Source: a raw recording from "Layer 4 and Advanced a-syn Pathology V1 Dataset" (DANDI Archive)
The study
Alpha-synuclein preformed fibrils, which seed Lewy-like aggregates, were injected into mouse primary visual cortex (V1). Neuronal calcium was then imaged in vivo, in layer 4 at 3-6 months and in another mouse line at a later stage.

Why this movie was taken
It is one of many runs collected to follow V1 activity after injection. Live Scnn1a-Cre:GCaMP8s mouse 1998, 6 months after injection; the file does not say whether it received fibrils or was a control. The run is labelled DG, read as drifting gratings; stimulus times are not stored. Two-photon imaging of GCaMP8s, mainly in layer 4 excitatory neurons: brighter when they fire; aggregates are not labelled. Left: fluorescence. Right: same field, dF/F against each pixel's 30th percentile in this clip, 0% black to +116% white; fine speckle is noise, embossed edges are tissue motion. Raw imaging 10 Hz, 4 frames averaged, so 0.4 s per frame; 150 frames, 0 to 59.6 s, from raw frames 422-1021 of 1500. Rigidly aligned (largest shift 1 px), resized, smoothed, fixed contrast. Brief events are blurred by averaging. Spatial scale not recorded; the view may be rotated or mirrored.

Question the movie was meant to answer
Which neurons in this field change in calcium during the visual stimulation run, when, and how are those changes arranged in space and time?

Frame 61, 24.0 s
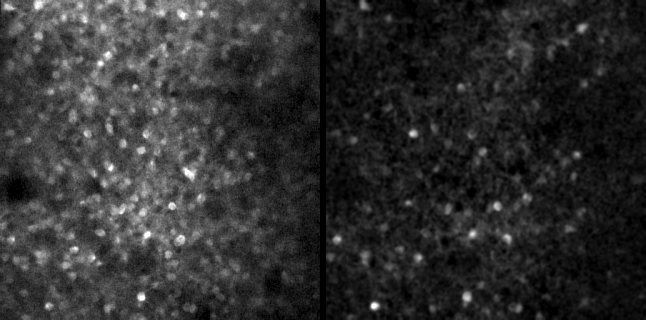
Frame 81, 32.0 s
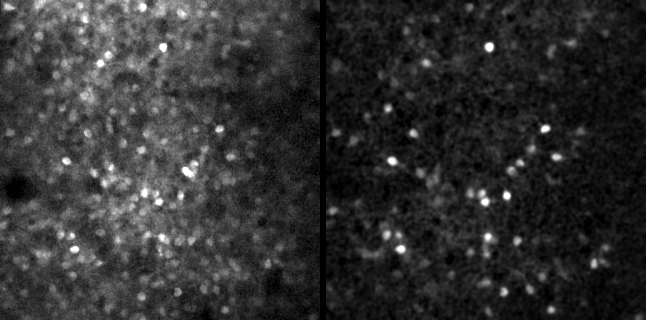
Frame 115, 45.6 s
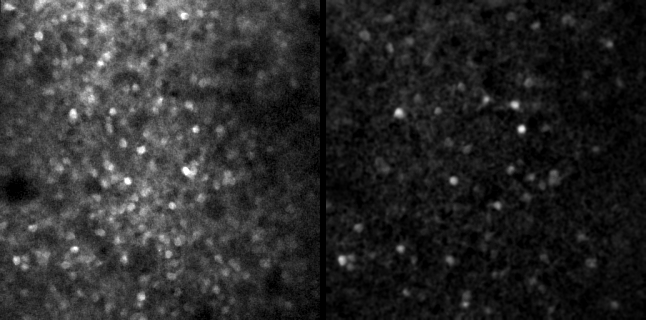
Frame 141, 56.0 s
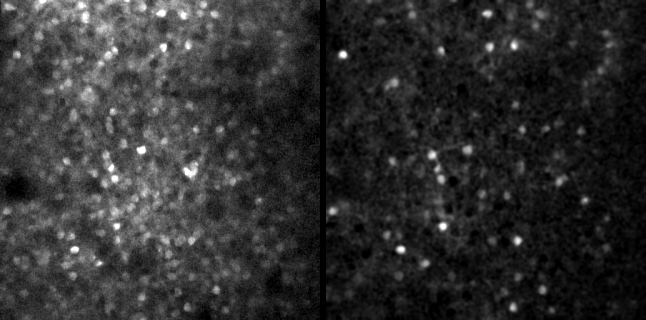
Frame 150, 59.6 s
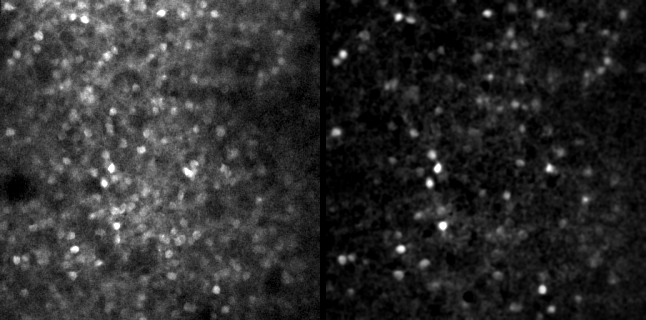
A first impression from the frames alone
A silent neuron joins nearly every cycle after about 19 s and then grows. The kymograph shows no positive signal at this soma for the first four or five cycles. A weak event follows at about 19 to 20 s, a larger one at 23 to 24 s, then strong events from about 31 s on most later cycles. Its neighbours along the line do not change this way. A sharply tuned cell shown changing gratings should not answer nearly every cycle, and a broadly tuned cell should not be silent for the first 18 s. Inference: a change in gain or state, short-term potentiation of its input, or gradual entry into the focal plane.

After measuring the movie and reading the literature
Quiet neuron switches on mid-run, as others do
In this one-minute recording from mouse visual cortex, one nerve cell stays almost quiet for about 18 seconds and then brightens on nearly every 4-second cycle, but about 2% of cells across six movies, including one from a run labelled spontaneous, switch on or off in a similar way, so it is probably ordinary slow change whose cause was not tested.

The tests that would settle the cause cannot be run: stimulus order, running, pupil and depth are not stored. What follows is about what is seen.

Layer 4 cells are the first main cortical stage for visual input, so a cell that ignores several cycles and then joins almost every one deserves a check. The field brightens every 4.0 s, which fits a repeated stimulus.

The change is real in the linear signal. The soma is nearly flat from 2 to 17 s, rises at 19, 23 and 27 s, and from 30.8 s reaches about twice its resting level, while surrounding tissue stays level. The field mean is the same early and late.

Three parts of the first description change. The cell was not simply silent: the clip opens with its fluorescence raised and falling, at its own position, so it probably paused for about four cycles. Starting the excerpt there, and a baseline set at the 30th percentile of a mostly active clip, create the look of a first onset. It does not keep growing: it steps at 18.8 and 30.4 s, then stays level, also in unclipped pixels. The troughs rise too, so sustained elevation or calcium summation contributes.

The decisive comparison is with other cells. By one fixed rule, 40 of 1711 ROIs in six movies switch on or off for at least 16 s, against 1.8 after shuffling; the excess holds at four thresholds. It is clear in main and in four of five others, including six of 288 ROIs in the one movie from a run labelled spontaneous. So such switching does not need gratings. The shuffle removes all slow correlation and therefore does not identify a cause.

Evidence against my reading: main is one-sided (9 on, 1 off), some onsets are shared, and this cell's slow trace correlates with residual image shift (0.44 and -0.59). The step survives shift regression, and the outline is there from the start, but depth drift is not excluded. A late run of one preferred stimulus is disfavoured (p=0.72) by a weak test.

The best account is ordinary slow change in single-cell activity, perhaps helped by arousal, about 65% likely. Gain and offset fluctuations are established in V1 and locomotion affects layer 4 excitatory cells. Potentiation is poorly supported; the nearest layer 4 study reports somatic adaptation. Treatment is unrecorded, so no disease meaning follows. No source paper was found. This is a modest new example of known variability.

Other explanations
1. Preferred stimulus absent early, frequent later (12%). For: order unknown. Against: evoked patterns in the last seven cycles are no more alike than random sets of seven (-0.087 against -0.073, p=0.72); but the largest pair similarity in main (0.24) barely exceeds the shuffled 95th percentile (0.20), so the test is weak. Lag-1 similarity is -0.08. Switching also occurs in a spontaneous run.

2. Soma drifting into focus (9%). For: slow correlation with residual shift (0.44, -0.59); a shift change near 30 s; low-variance pixel correlation falling from 0.968 to 0.947; main mostly ON. Against: the outline is visible from the start, centroid varies by 0.7 px or less, spread 3.2-3.4 px; no lasting shift beyond about 0.3 px; the step survives shift regression, which tests lateral shift and not depth; the field mean is flat.

3. Running or arousal acting on this and some other cells (9%, may overlap the main explanation). For: published layer 4 effects; shared onsets at 30.8, 38.4 and 47.2 s; slow partners r 0.80-0.84. Against: no step in the field mean, slow r with it -0.20.

4. Short-term potentiation of its input (3%). Against: steps and plateau, probable earlier activity, OFF cells, spontaneous run. Not excluded.

5. Display or projection artefact of the change itself (2%). A single plane was imaged, with no projection. Averaging 4 raw frames blurs events but cannot make an 18 s quiet period. Resizing and smoothing mix nearby pixels, but the ring is flat. The excerpt (600 of 1500 raw frames) does create the impression of a first-ever onset, and the percentile baseline exaggerates silence.

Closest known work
Nearest: PMC4534383 (passages opened). Trial-to-trial V1 variability in anaesthetised cats and quietly awake mice is modelled as shared multiplicative gain plus additive offset, and it cites single-neuron gain models. Same: a cell's response varies from trial to trial. Differs: factors shared by the population; here the field mean does not move. Left as new: only this example and a count (40 of 1711 ROIs) in layer 4-targeted GCaMP8s movies, not a mechanism.
PMC6971207 (passages opened): layer 4 excitatory cells, some in Scnn1a-Cre mice, phase-reversing gratings. Same: cell class and within-session change. Differs: somatic change is reduction and adaptation, opposite in sign.
PMC5030095 (passages opened): locomotion modulation of layer 4 excitatory cells. Differs: running was measured there.
PMC8643497 (passages opened): more spontaneous activity, whisking response and synchrony in somatosensory layer 2/3 nine months after fibrils. Differs: area, layer, population effect; treatment here unknown.
PMC8397750 (passages opened): gain variability across weeks, layer 2/3, natural movie.
PMC8397766 and PMC10956720 (not opened; abstracts only): grating response stability across sessions; single-cell trial-to-trial variability.

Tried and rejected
Matching the field to other runs of the mouse: failed. 'Each cell at its own time': dropped, since onsets are shared at 30.8, 38.4 and 47.2 s. Clustering at 47-48 s from the split search: not used, as the search ended at 48 s. 'Whole-field shifts at most 0.3 px': corrected; that was for block images, single frames reach 0.5 px. Grouping by shared stimulus: weak test. Slow partners as proof of an ensemble: not claimed, slow traces correlate by chance. A ceiling read from display height: rejected for clipping, rechecked on rim pixels.

